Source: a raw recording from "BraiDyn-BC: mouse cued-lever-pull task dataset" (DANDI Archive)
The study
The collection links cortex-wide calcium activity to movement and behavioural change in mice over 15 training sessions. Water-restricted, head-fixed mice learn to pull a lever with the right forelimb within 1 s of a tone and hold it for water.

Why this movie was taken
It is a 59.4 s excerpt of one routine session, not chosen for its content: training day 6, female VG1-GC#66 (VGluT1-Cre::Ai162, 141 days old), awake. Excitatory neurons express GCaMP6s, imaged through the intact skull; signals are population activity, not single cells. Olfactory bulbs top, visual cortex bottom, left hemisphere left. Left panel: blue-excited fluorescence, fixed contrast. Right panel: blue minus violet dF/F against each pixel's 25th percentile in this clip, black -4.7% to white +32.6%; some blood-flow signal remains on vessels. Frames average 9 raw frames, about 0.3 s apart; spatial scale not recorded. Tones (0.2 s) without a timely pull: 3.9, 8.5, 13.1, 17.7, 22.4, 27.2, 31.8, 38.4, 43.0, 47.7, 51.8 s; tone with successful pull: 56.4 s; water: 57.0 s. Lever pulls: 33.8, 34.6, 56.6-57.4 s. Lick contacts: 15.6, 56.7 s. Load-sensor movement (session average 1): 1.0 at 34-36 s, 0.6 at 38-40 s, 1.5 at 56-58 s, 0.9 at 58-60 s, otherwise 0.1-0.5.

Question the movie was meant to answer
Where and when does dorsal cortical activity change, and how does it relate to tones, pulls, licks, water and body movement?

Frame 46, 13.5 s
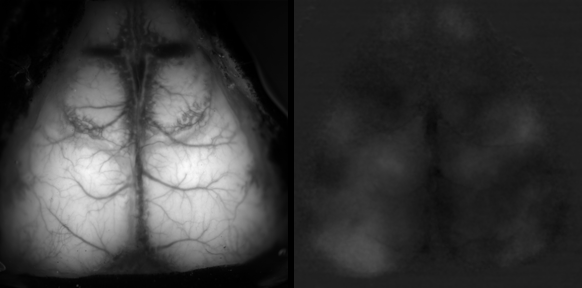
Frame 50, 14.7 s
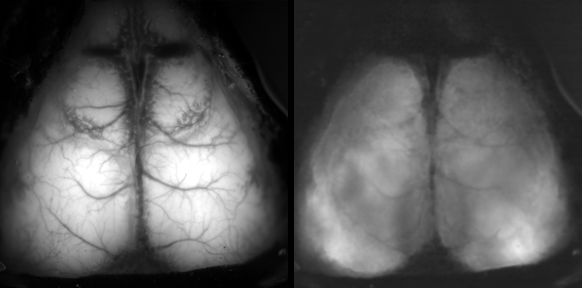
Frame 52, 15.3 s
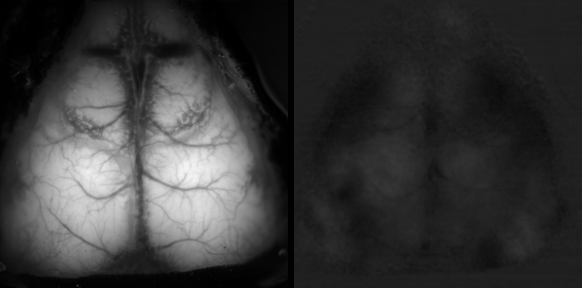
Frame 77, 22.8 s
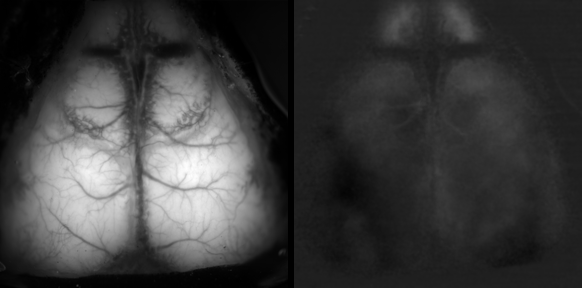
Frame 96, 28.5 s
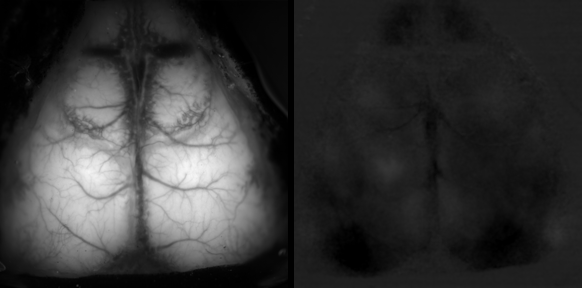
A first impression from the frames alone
Cortex-wide events come in pairs about 2 s apart, and the two members recruit partly complementary areas. At 27.0 s visual cortex is strongest and medial parietal cortex is left out as two oval lows. At 28.8 s medial parietal cortex joins and a pocket of right visual cortex is left out. The 9.9/11.7 s pair shows the reverse order: medial parietal cortex takes part and the right visual pocket is low at 9.9 s, then visual cortex is strong and the parietal ovals are excluded at 11.7 s. The notes treat these as separate events with varying leaders. Inference: a shared drive may recur at about 2 s while each area has its own recent-use refractoriness, so the second event fills in what the first missed. Other pairs with similar spacing (31.8/33.9 and 39.3/41.1 s) may belong, but the first of these includes a pull. With so few pairs, this could be chance.

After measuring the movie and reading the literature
Brain-wide flashes: no sign of complementary pairs
In one minute from one largely still mouse, brief cortex-wide flashes changed pattern from one to the next, but the four close pairs of flashes did not show the second systematically filling in what the first missed.

First, what could not be tested: violet-only maps, full sessions and video were unavailable, and one minute gives 13 large events and four close pairs. Cause and mechanism are therefore untested.

While this mouse sat largely still and missed most tones, its dorsal cortex produced brief, bilateral, cortex-wide calcium rises. All four events named by the reader are real, with similar contrasts in uncorrected fluorescence. The medial parietal ovals do swap in both named pairs: about 12.5% then 5%, and about 6.5% then 12-16%. The right visual pocket swaps in both pairs relative to neighbouring tissue (ratio 0.68 to 0.97, then 1.18 to 0.74). In absolute terms it swaps in only one; in the first pair it stayed near 18%. So the description of these two pairs is mostly right.

The generalisation is not. Pairing near 2 s is no commoner than chance: 4 of 12 intervals against 3.1 expected, no autocorrelation peak, no excess in five other movies. Further events follow the first pair at 12.6 and 14.7 s. Complementarity predicts that the second map is unusually unlike the first. In 3 of 4 close pairs it is more alike than the average pair (mean +0.40 against -0.10). Taken region by region, successive events are opposite in 2 of 4 pairs, both for parietal cortex and for the pocket, as chance gives. Areas active in the preceding 1-3 s are not recruited less in any of six movies, by a test that recovered a modest imposed effect in five.

Some results point the other way. The only close pair in each of two other mice has dissimilar peak maps (-0.56, -0.74; neither significant). Both pocketed events follow visual activity and a visual trough. The pair test would miss an imposed effect of half strength. A weak effect is thus not excluded.

Averaging to 0.3 s influences the impression: depending on the frames chosen, the second pair's maps correlate 0.23 to 0.69, and the reader compared the least similar combination. It does not create the parietal contrast. The apparent extra similarity of close pairs is not a finding: it fades without pull events.

Cortex-wide events with recurring motifs are known (PMC5401891; PMC5328594), and local adaptation is a known model mechanism (PMC8790481). The source-paper passages read do not discuss event pairs. My inference, about 75%, is irregular spontaneous events with variable recruitment.

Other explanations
(1) Shared drive every ~2 s with area-specific refractoriness: about 7%. For: the swaps in 2 of 2 named pairs and two isolated negative pairs in other mice. Against: no interval excess in 0 of 6 movies, positive map similarity in 3 of 4 main-movie pairs, no pre-activity effect.
(2) Short-lived motif persistence within ~2.5 s: about 10%. For: nominal p 0.01-0.03 on peak and increment maps. Against: p 0.09-0.10 without pull events, 0.13-0.16 with a ~3 s window, 0.10-0.21 on onset frames at prominence 8 and 5, absent in #61.
(3) Small movements select the parietal pattern: about 15% as a contributor, overlapping with the main explanation. For: parietal/mean ratio is highest at the 57.6 s pull (1.56) and 1.13 at 33.9 s. Against: load sensor is low at both named pairs (0.1-0.3, record), though 2 s bins and no video could miss twitches.
(4) Processing artefact: under 3% for the events, about 10% as the source of the apparent complementarity of the frames compared. Per-pixel baseline subtraction cannot create the increment-map results; raw blue agrees. The 0.3 s averaging matters: maps of neighbouring frames within one event correlate 0.72-0.98 in 12 of 13 events and 0.38 in one, and pair correlation ranges 0.45-0.75 (first pair) and 0.23-0.69 (second) with the frames picked. The parietal contrast survives in every bright frame tabulated. Violet alone could not be checked.
(5) GCaMP-line epileptiform events: under 5%. The source paper reports none; published ones are brief and typically absent in visual cortex. A 0.3 s frame cannot measure brief width.

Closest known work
Nearest: PMC5401891 (opened passages): global wave events recruiting >=50% of imaged cortex fall into recurring motifs from deep anaesthesia towards waking. Same: cortex-wide events of varying pattern. Differs: voltage indicator, anaesthesia to awakening, propagation phase; no dependence on the previous event in the passages read. What would be left as new is only that history dependence, which my tests do not support.
PMC6510533 (opened passages): bilateral ongoing activity in mice in a task; no event pairs.
PMC5328594 (opened passages): spontaneous mesoscale motifs in awake and anaesthetised GCaMP mice, via spike-triggered maps.
PMC8790481 (opened passages): human whole-brain sleep model in which local adaptation gives local and global slow oscillations; the same type of mechanism, not mouse data.
PMC5604087 (opened passages): epileptiform GCaMP events with a 0.5-1 s refractory period.
PMC9722264 (abstract only): state-dependent local versus cortex-wide activity.
Eight searches showed no report of complementary event pairs.

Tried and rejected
Tests run: peak detection at several prominences; intervals against random placement; autocorrelation; residual-map similarity on peak, increment, averaged and onset frames, with and without pull events, wider window; preceding activity versus recruitment with injected positive controls; region-by-region opposition, frame-choice sensitivity; raw blue. Not possible here: violet-only maps, full sessions, video.
Rejected: a 'persistence' claim (four pairs, one clip, uncorrected p, fades in variants). Corrected from my first draft: I said there was nothing for the second event to fill in at the first pocket; its absolute level did not rise, but its share relative to lateral tissue did (0.68 to 0.97). Empty comparisons in two movies without close pairs ('p lower 0.0') were ignored. One of six movies (day 8, same mouse) lacked power at injected 0.3 (p=0.42) and there preceding activity correlated positively with recruitment.

